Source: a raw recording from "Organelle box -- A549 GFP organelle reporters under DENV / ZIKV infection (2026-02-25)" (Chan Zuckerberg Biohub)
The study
Live A549 human lung adenocarcinoma cells, each well carrying one GFP-tagged organelle marker (EDC4, MAP1LC3B, NCLN, ATP1B3 or GOLGA2), were imaged in 3D every 6 hours on a spinning-disk confocal under four conditions: two uninfected replicate wells, Dengue virus and Zika virus. The collection pairs organelle reporters with label-free images over an infection time course.

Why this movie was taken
It is one uninfected control field, well B4, for comparison with infected wells carrying the same marker. No virus was added. Left: GFP-tagged ATP1B3, a plasma membrane marker, as a maximum projection that may not span the full cell depth, shown with gamma 0.7; the brightest parts can saturate. Right: label-free phase reconstructed from brightfield, one plane of the same field. Scale 0.352 µm per pixel. There are only 4 frames, at 0, 6, 12 and 18 h after the first frame, so cells can move, divide or detach unseen between them. Bleaching, drift and focus are not corrected. Fields of one well may overlap and are not independent replicates. The field was not chosen for what it shows and may be uneventful.

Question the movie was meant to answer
Without virus, how do the ATP1B3 signal and the cells' shape, number and arrangement compare across 18 h?

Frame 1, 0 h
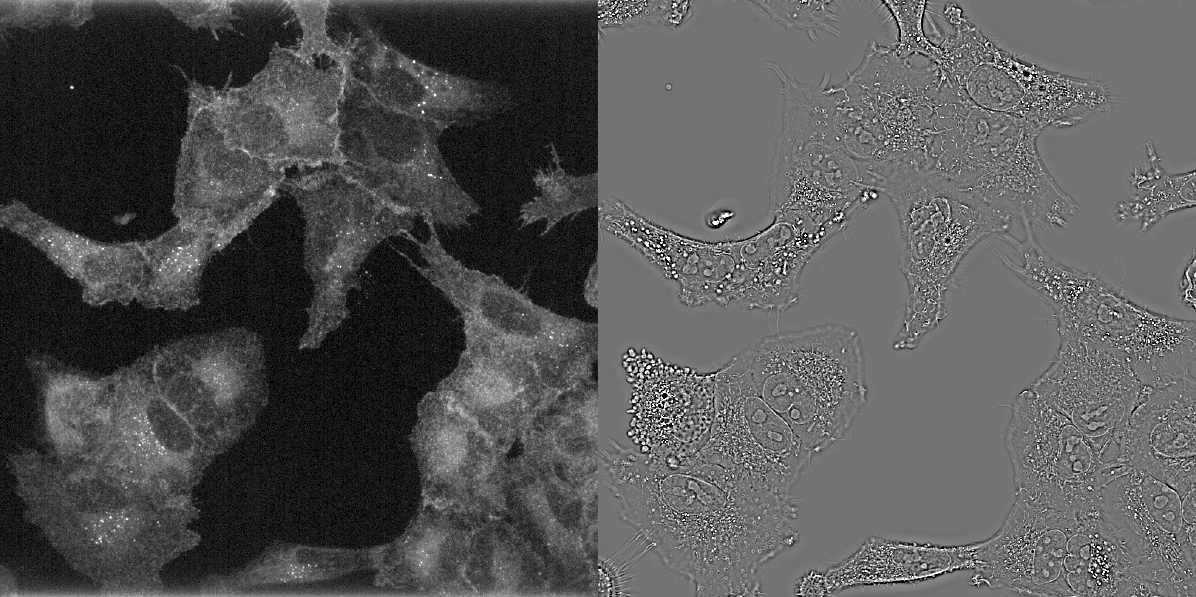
These A549 cells, an alveolar-type lung carcinoma line, carry GFP on ATP1B3, the β3 subunit of the Na,K-ATPase. In cells generally, the β subunit helps the catalytic α subunit fold, and only assembled pairs leave the ER [PMC8192048]. At the surface the pump exports three sodium ions for every two potassium ions imported, sustaining the gradients behind cell volume, membrane potential and nutrient uptake. The tag reports where the β subunit is, not pump activity. This uninfected field sets how much marker, shape and cell number drift without virus, the baseline for judging dengue or Zika effects.

At the start the cells form subconfluent islands covering about half the substrate, so they have room to spread and divide. ATP1B3 covers the cell surfaces and brightens into lines where neighbours meet, as expected where two membranes lie side by side. Nuclei are dim, while bright puncta and a juxtanuclear haze in many cells are probably endosomes, lysosomes or Golgi carrying the protein in transit. Free edges bear spikes and thin tethers, consistent with protrusion or retraction; one frame cannot say which. Most cells are flat with clear nucleoli. A round cell cut off by the field corner below the lower-left island holds on by long straight fibres, perhaps rounded for mitosis. One cell in that island is packed with round vesicles, largest at its free margin, perhaps lipid droplets, vacuoles or blebs, possibly from stress.

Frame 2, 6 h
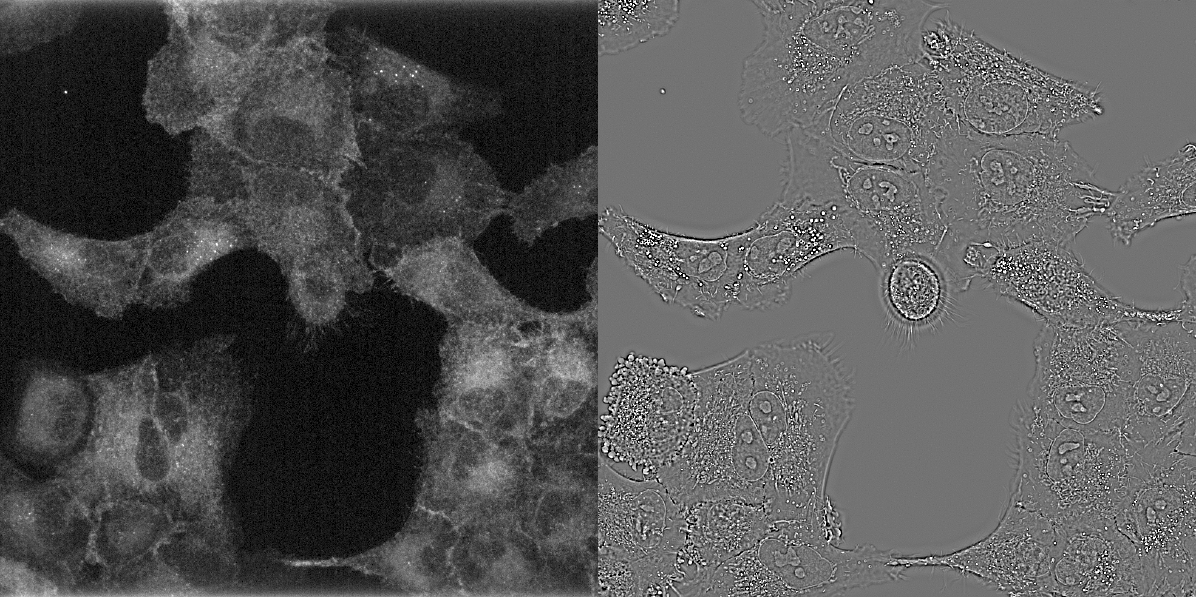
The islands remodel without virus: cells crawl, change partners and partly close the gaps, while ATP1B3 stays on their surfaces and at many contacts. The cell near the right edge, separate at 0 h, now touches the upper island through fine spikes, and thin processes link the lower-left and right islands. More cells fill the bottom of the lower-left island, by division or by arrival from outside the field.

Where a cell tapered into the gap, a compact round cell now sits, ringed by fine fibres that look like retraction fibres. This is probably mitotic rounding, in which cortical tension and osmotic swelling round the cell while the fibres keep it anchored. No chromosome plate is clear, so detachment or early death remains possible, and its identity with the tapered cell is unproven.

ATP1B3 puncta look fewer in several cells, perhaps from altered trafficking, though a focus shift could do the same. The vesicle-packed cell persists, so its state is not rapidly fatal.

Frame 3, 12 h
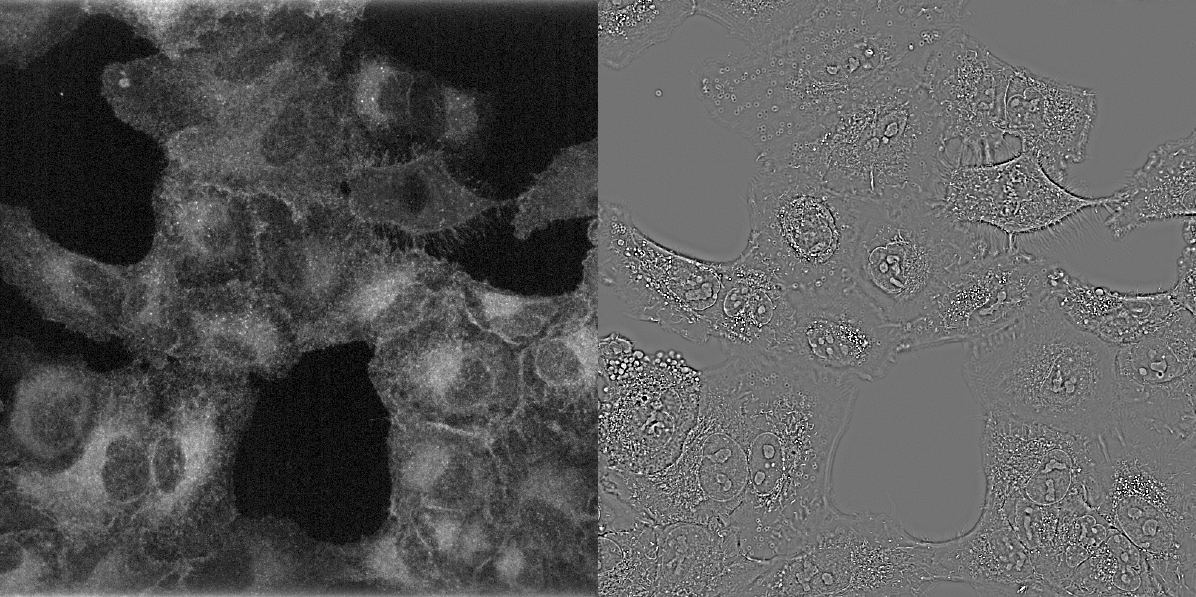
The separate islands have joined into a sheet around a smaller central opening, as crawling and spreading cells use free substrate and form new contacts; open substrate is now about 29% of the field, down from about 40% at 6 h. ATP1B3 remains across their surfaces and at several of the new borders, with a juxtanuclear haze that is probably partly protein in transit and partly thicker cytoplasm.

The round cell is gone, and flat cells with clear nuclei occupy its area. This fits mitotic exit and respreading better than death in place, but detachment and replacement by neighbours went unsampled. At the upper right, two nuclei now flank a border where one cell lay at 6 h, probably another division.

The cell below that pair has drawn in, leaving rows of parallel ATP1B3-bearing fibres along its inward-curved edges. It is probably in mitosis: the nucleus with nucleoli seen there at 6 h has no outline now, and a ragged band about 6 µm wide, resembling chromosomes gathering on a plate, crosses a central zone poor in ATP1B3. The fibres are then mitotic retraction fibres, left where tip adhesions held as the edge withdrew, and this cell is dividing without becoming fully round. Ordinary contraction is less likely but not excluded without a DNA label.

The vesicle-packed cell persists with a clear nucleus, and its free margin is still lined by vesicles of about 2 µm. Control cells therefore round, retract and carry vesicles without virus.

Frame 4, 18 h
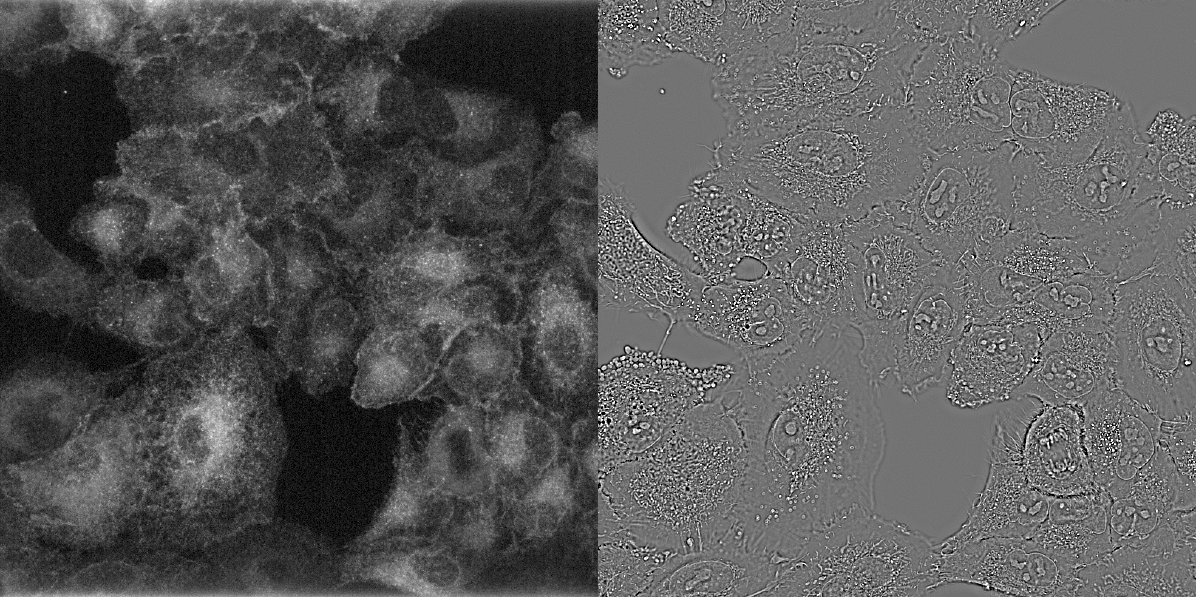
A cell on the right is caught in anaphase, direct evidence that control cells here divide: two facing rows of finger-like chromosomes lie about 11 µm apart inside a thick-edged cell, in a zone poor in ATP1B3, with short retraction fibres on its free side. The sheet meanwhile closes gaps and packs more tightly, especially on the right, where more nuclei lie in smaller territories; open substrate falls from about 29% to 18% of the field. Arrival from outside may add to division.

The cell that had drawn in on fibres at 12 h has been replaced by broad, thin cytoplasm that fills the gap beside it. Two flat nuclei lie on opposite sides of its former band, along the axis a spindle would have taken, so they are probably its respread daughters, though the division was unsampled. Cells also push into the central opening, narrowing its upper part. Two compact cells there share a bright ATP1B3 border, as closely apposed membranes would, and may be recent daughters.

On the left, cells behave unevenly. Compact cells advance into the upper gap, while the gap beside the vesicle-packed cell widens a little and a fine tether spans it. A small hole now lies within the sheet; a junction may have opened there, or advancing cells enclosed a pocket. The vesicle-packed cell survives, with vesicles or blebs still lining its free edge.

ATP1B3 keeps its surface and juxtanuclear pattern throughout, although brightness differs among cells. Without virus, marker distribution therefore changes less than shape, crowding and contacts.

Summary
A549 cells behave here as motile epithelial cells: they spread, divide and attach to neighbours while ATP1B3, the Na,K-ATPase β3 subunit, stays on their surfaces. At 0 h they form islands with open substrate between them, and ATP1B3 lines many contacts. By 6 h cells have changed partners and thin processes bridge gaps. One cell has rounded up on fibres, probably for mitosis. By 12 h flat cells occupy its place and the islands have joined around a smaller opening. Another cell has drawn in on ATP1B3-bearing fibres, with no nuclear outline and a chromosome-like band, so it too is probably in mitosis; by 18 h flat cells cover its area. A further cell is in anaphase at 18 h. The sheet is then more crowded, especially on the right. One left gap widens while another is invaded, so expansion is not one-way. Division clearly contributes, but none was followed from start to finish, and cells also cross the field edges. A vesicle-packed cell appears to persist throughout. ATP1B3 shows location, not pump activity.

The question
The movie answers this partly. Between 0 and 18 h nuclei counted by eye rise from about 20 to about 30, open substrate falls from about 47% to 18% of the field, and islands become a sheet with gaps, most clearly by 12 h. Shape varies among flat, elongated, drawn-in and rounded cells (6 and 12 h), and at least some of the rounding or retraction is probably mitotic. ATP1B3 keeps its surface and juxtanuclear pattern in all four frames, but bright puncta per cell area fall by about half or more, mostly between 0 and 6 h, and the haze becomes somewhat more prominent. Three other uninfected fields also gain cover and lose puncta, at different paces. Intensity cannot be compared reliably because bleaching and focus are uncorrected. Division, arrival and loss cannot be separated at six-hour intervals. A few control fields cannot establish normal variation, and this record alone cannot show a viral effect; more replicates and the infected wells are needed.

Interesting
First, the vesicle-packed cell's vesicle-rich free margin carries little ATP1B3 signal in all four frames. The vesicles could be lipid droplets or vacuoles lacking the pump rather than surface blebs. Confidence is low, since the projection may miss their depth. A neutral-lipid dye, a lysosome marker and full z-stacks would distinguish these.

Second, ATP1B3 puncta become sparser after 0 h here and in three other control fields from two wells. The endosomal or lysosomal pool may shrink as cells settle or crowd. The decline is fairly clear, its cause uncertain, since bleaching or focus could contribute. Fixed focus, LAMP1 or Rab co-labelling, and different starting densities would test this.

Third, the probable mitotic cell at 12 h stays spread between ATP1B3-bearing fibres, and flat cytoplasm with two nuclei on opposite sides covers that area by 18 h. In other cultured cells daughters respread along retraction fibres into the mother's footprint [PMC7614879], and the same may happen here. I am fairly confident of mitosis and retraction fibres, but not that they guided anything. A DNA label with imaging every few minutes, and fibre cutting or integrin inhibition, would test this.

